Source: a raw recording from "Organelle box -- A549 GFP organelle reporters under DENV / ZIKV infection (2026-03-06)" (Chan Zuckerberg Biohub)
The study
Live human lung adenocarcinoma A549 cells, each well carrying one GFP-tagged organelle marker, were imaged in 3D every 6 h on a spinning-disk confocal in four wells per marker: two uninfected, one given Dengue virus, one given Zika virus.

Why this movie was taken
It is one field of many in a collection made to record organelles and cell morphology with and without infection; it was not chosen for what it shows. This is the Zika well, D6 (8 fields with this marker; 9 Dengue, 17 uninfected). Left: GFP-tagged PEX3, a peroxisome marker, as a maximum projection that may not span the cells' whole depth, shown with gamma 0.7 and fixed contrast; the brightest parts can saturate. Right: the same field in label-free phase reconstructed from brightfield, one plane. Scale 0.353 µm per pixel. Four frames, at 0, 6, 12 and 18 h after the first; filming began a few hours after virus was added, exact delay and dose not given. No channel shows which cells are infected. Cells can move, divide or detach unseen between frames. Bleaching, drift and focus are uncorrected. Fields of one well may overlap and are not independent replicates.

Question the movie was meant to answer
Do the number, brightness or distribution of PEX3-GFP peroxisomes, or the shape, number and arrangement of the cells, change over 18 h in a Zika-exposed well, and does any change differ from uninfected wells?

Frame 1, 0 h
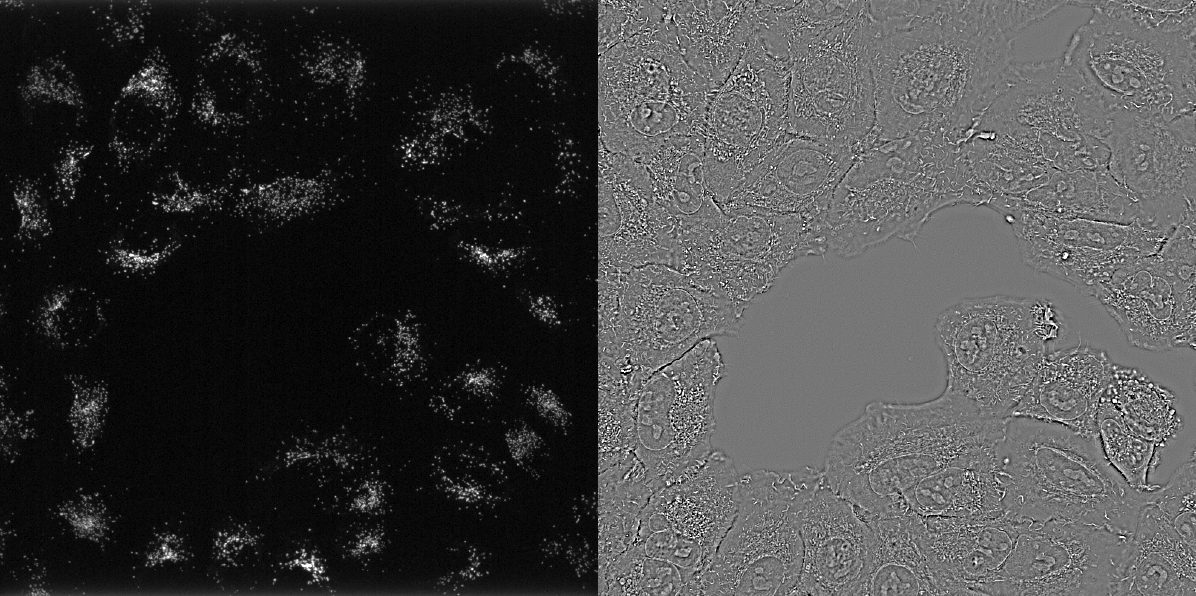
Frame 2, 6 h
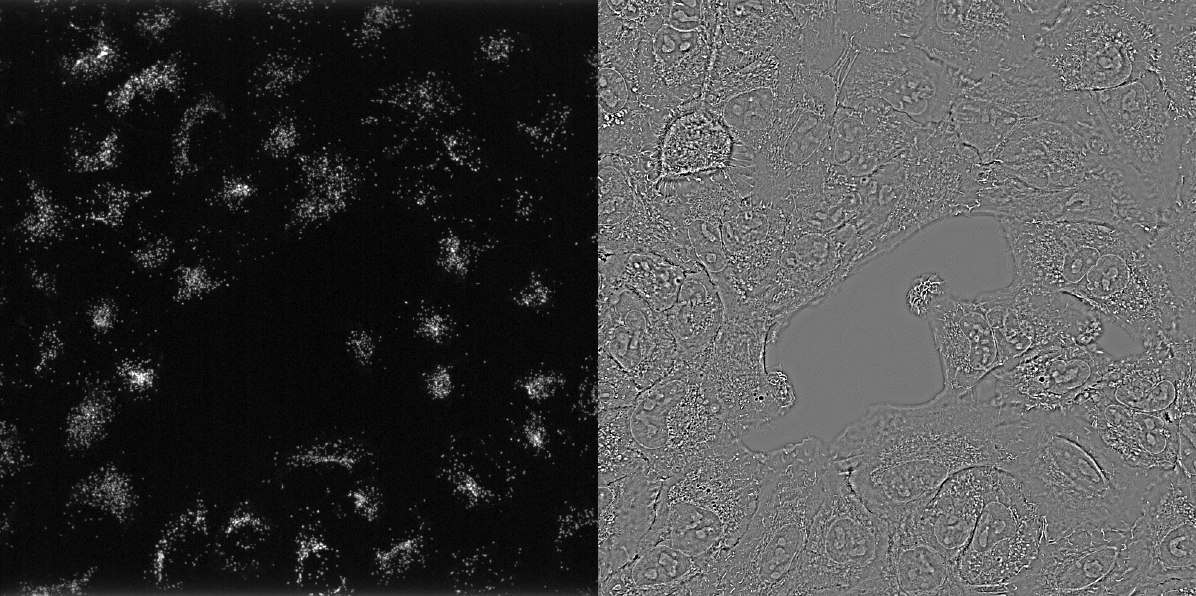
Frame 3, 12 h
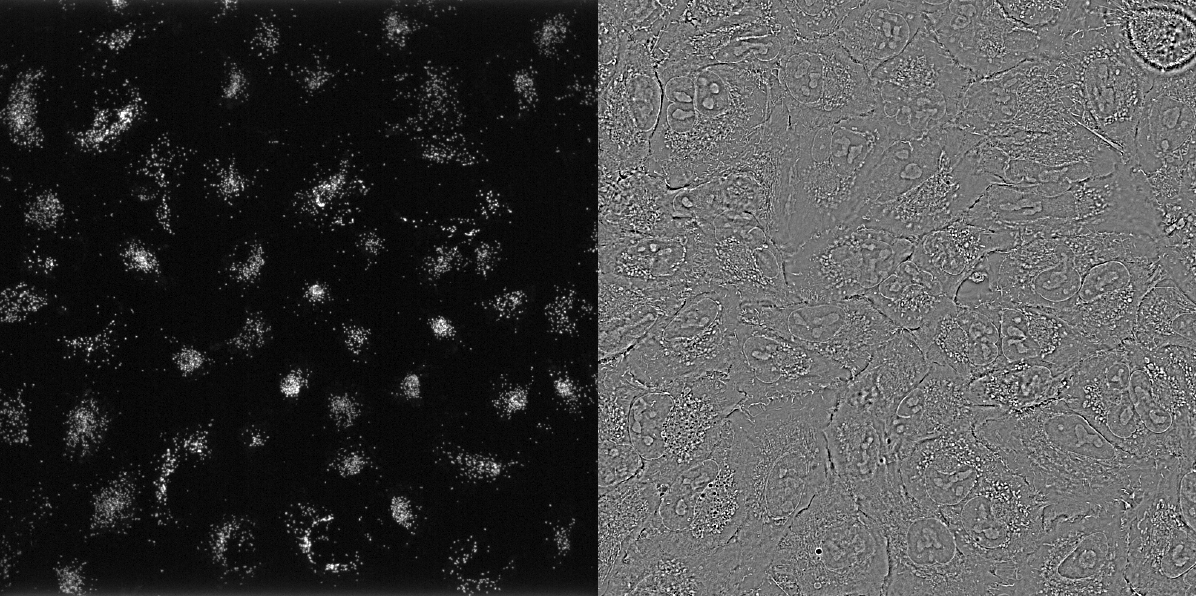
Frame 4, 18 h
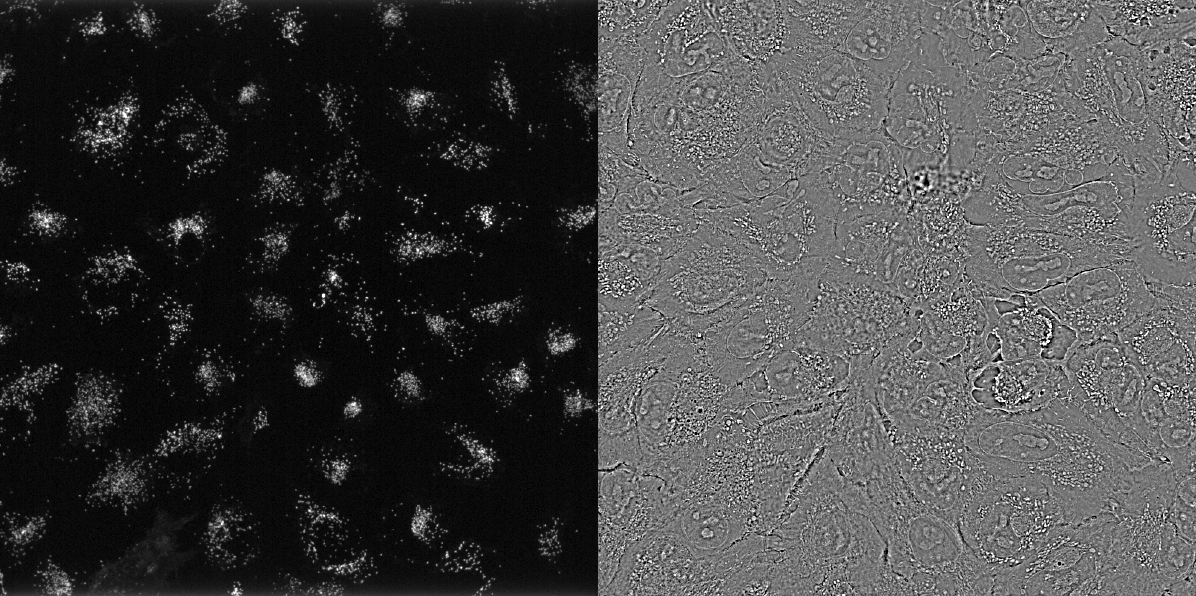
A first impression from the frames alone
Peroxisomes pack into a juxtanuclear area that excludes coarse granules. At 12 and 18 h many cells hold PEX3 dots in tight round clusters in a granule-poor area beside the nucleus. The notes measure cluster centre-to-surround signal rising from about 5 to 9 times, then 7, while uninfected fields stay near 4-6. Organelles are sorted here: peroxisomes go in and granules stay out, which plain crowding would not obviously do. Zika is known to gather ER into perinuclear replication compartments, and peroxisomes held on or near that ER could be trapped in them. A change in dynein-driven transport toward the centrosome would look similar. Infection is unmarked, and both Zika fields come from one well.

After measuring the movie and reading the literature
Peroxisomes bunch beside the nucleus in virus-exposed wells
In four filmed fields from one Zika and one Dengue well, peroxisomes drew into tighter clumps beside the nucleus over 18 hours, while in four fields from two uninfected wells they stayed on average about as spread out as before; which cells were infected, and the cause, are unknown.

No channel shows infection, the ER or the centrosome, and there is one well per virus. What follows is a comparison of wells, with the cause untested.

Peroxisomes normally scatter around the nucleus. In this Zika field they draw in: the radius holding half of a cell's PEX3 signal falls from 4.38 µm to 3.69 µm at 12 h and 3.84 µm at 18 h. Overlays show round clusters in a smooth pocket beside the nucleus, edged by coarse granules. The pocket is not in most cells: scored blind on phase alone, it was present in 2 of 10 cells here, 7 of 20 across two Zika fields, and 1 of 20 uninfected.

The comparison across wells is the useful result. Four of four virus-exposed fields compact, by 0.61 to 1.64 µm, and four of four uninfected fields move by 0.05 to 0.24 µm (12 and 18 h averaged). The two sets also separate under two other detection settings. The largest change is in Dengue, so it is not special to Zika. At 18 h alone one sparse uninfected field dips as far as the weaker Zika fields under one setting. Crowding is a poor explanation: one Zika field is closed throughout and still tightens, and a dense uninfected field does not. That Zika field looked unchanged until I separated neighbouring cells, and is the weakest repeat.

Granule exclusion is less specific. Tighter clusters contain fewer granules than their surroundings, but compact uninfected cells show a milder version and one control drifts as far over time. By the first reader's own refutation test, the arrangement exists without virus, less often and less strongly. Active sorting is not supported beyond that.

Projection matters. Taller cells, or faint outer dots lost from a projection that misses part of the depth, could mimic compaction; overlapping dots in a maximum projection would instead hide some of it. One phase plane cannot show granules above or below the pocket. Processing and contrast are the same in all wells, so they would not by themselves separate them.

Zika and Dengue gather ER beside the nucleus from about 16 h after infection (PMC10754076), and hepatitis C relocates peroxisomes near its replication complexes (PMC10551450). Gathering at the centrosome would look alike. Published Zika work that I read concerns fewer peroxisomes; signal per cell shows no consistent fall here.

I judge a virus-associated compaction likely (about 70%), residence in the replication compartment open (about 35%), and the novelty a new case of a known kind. The record has no paper.

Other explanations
These overlap and do not sum to one.

1. Ordinary centrosome/Golgi gathering by dynein, raised by infection, stress or interferon: about 40% as the mechanism. For: juxtanuclear roundness, and a milder same arrangement in uninfected cells. Against: nothing decisive. RSV clusters mitochondria this way (PMC6598784, abstract only).

2. Well, position or handling difference: about 20%. For: one Zika and one Dengue well. Against: two wells share it, two control wells do not, and both sets start alike.

3. Crowding as the sheet closes: about 10%. For: the main field closes while tightening; Dengue late compactness rises with local crowding (Spearman 0.27). Against: -0.06 in Zika and -0.07 in uninfected; ZIKV_4 is closed throughout with 28-33 clusters and still tightens; uninfected2_8 reaches 33-38 clusters, nearly closed, without comparable change.

4. Taller cells, or peripheral dots lost from the projection: about 10%. Height and focus are not measured.

5. Display or saturation: under 5%. Contrast is fixed, saturation negligible.

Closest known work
Nearest opened: PMC10551450 (passages): hepatitis C relocates peroxisomes near its replication complexes in Huh-7 cells. Same kind of event; another genus of the same family, and no live time course or granule exclusion in what I read.

PMC10754076 (passages): Zika and Dengue concentrate ER in perinuclear compartments, moving inward independently of microtubules. Same viruses and place; ER not peroxisomes, HeLa imaging; no peroxisome hit in my word search.

PMC6678468 (passages): Zika lowers peroxisome number in fetal astrocytes and U251 cells at 48 h. Abundance, not position, in the passages read.

PMC8874546 (passages): Zika capsid lowers peroxisome abundance in A549; position not reported in the passages read.

Abstract only: PMC6598784 (RSV, mitochondria, dynein); PMC8435300 (Zika factories of deranged ER).

Left as new: live compaction of peroxisomes over hours in A549 wells given Zika or Dengue, with granules around the compact clusters.

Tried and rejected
Results against my reading:
- First fixed-circle measure: ZIKV_4 unchanged (0.388 to 0.398, p=0.36), main movie 0 v 18 h only p=0.03. Separating neighbours and removing its giant cell reversed ZIKV_4; I made that change after seeing the first result, so ZIKV_4 is the weakest repeat.
- At 18 h alone, under the setting I quote, uninfected2_5 falls 0.76 µm (5.62 to 4.86; 16 and 22 clusters), more than the main movie (-0.54) or ZIKV_4 (-0.69). Under the other two settings it falls 0.19 and 0.22. Its other late frame rises to 6.00.
- Granule exclusion over time is not clean: texture ratio -0.05 to -0.11 uninfected against -0.09 to -0.15 exposed; granule fraction -0.23 in uninfected2_8, as large as any exposed field.
- Blinded pocket score in the main movie only 2/10.
- Signal per cell fell in the main movie (125 to 106) while it rose in two uninfected fields (126 to 166, 120 to 160); it rose in ZIKV_3 (137 to 171). Mild depletion is not excluded; organelles were not counted.
- Nuclear indentation not measured.

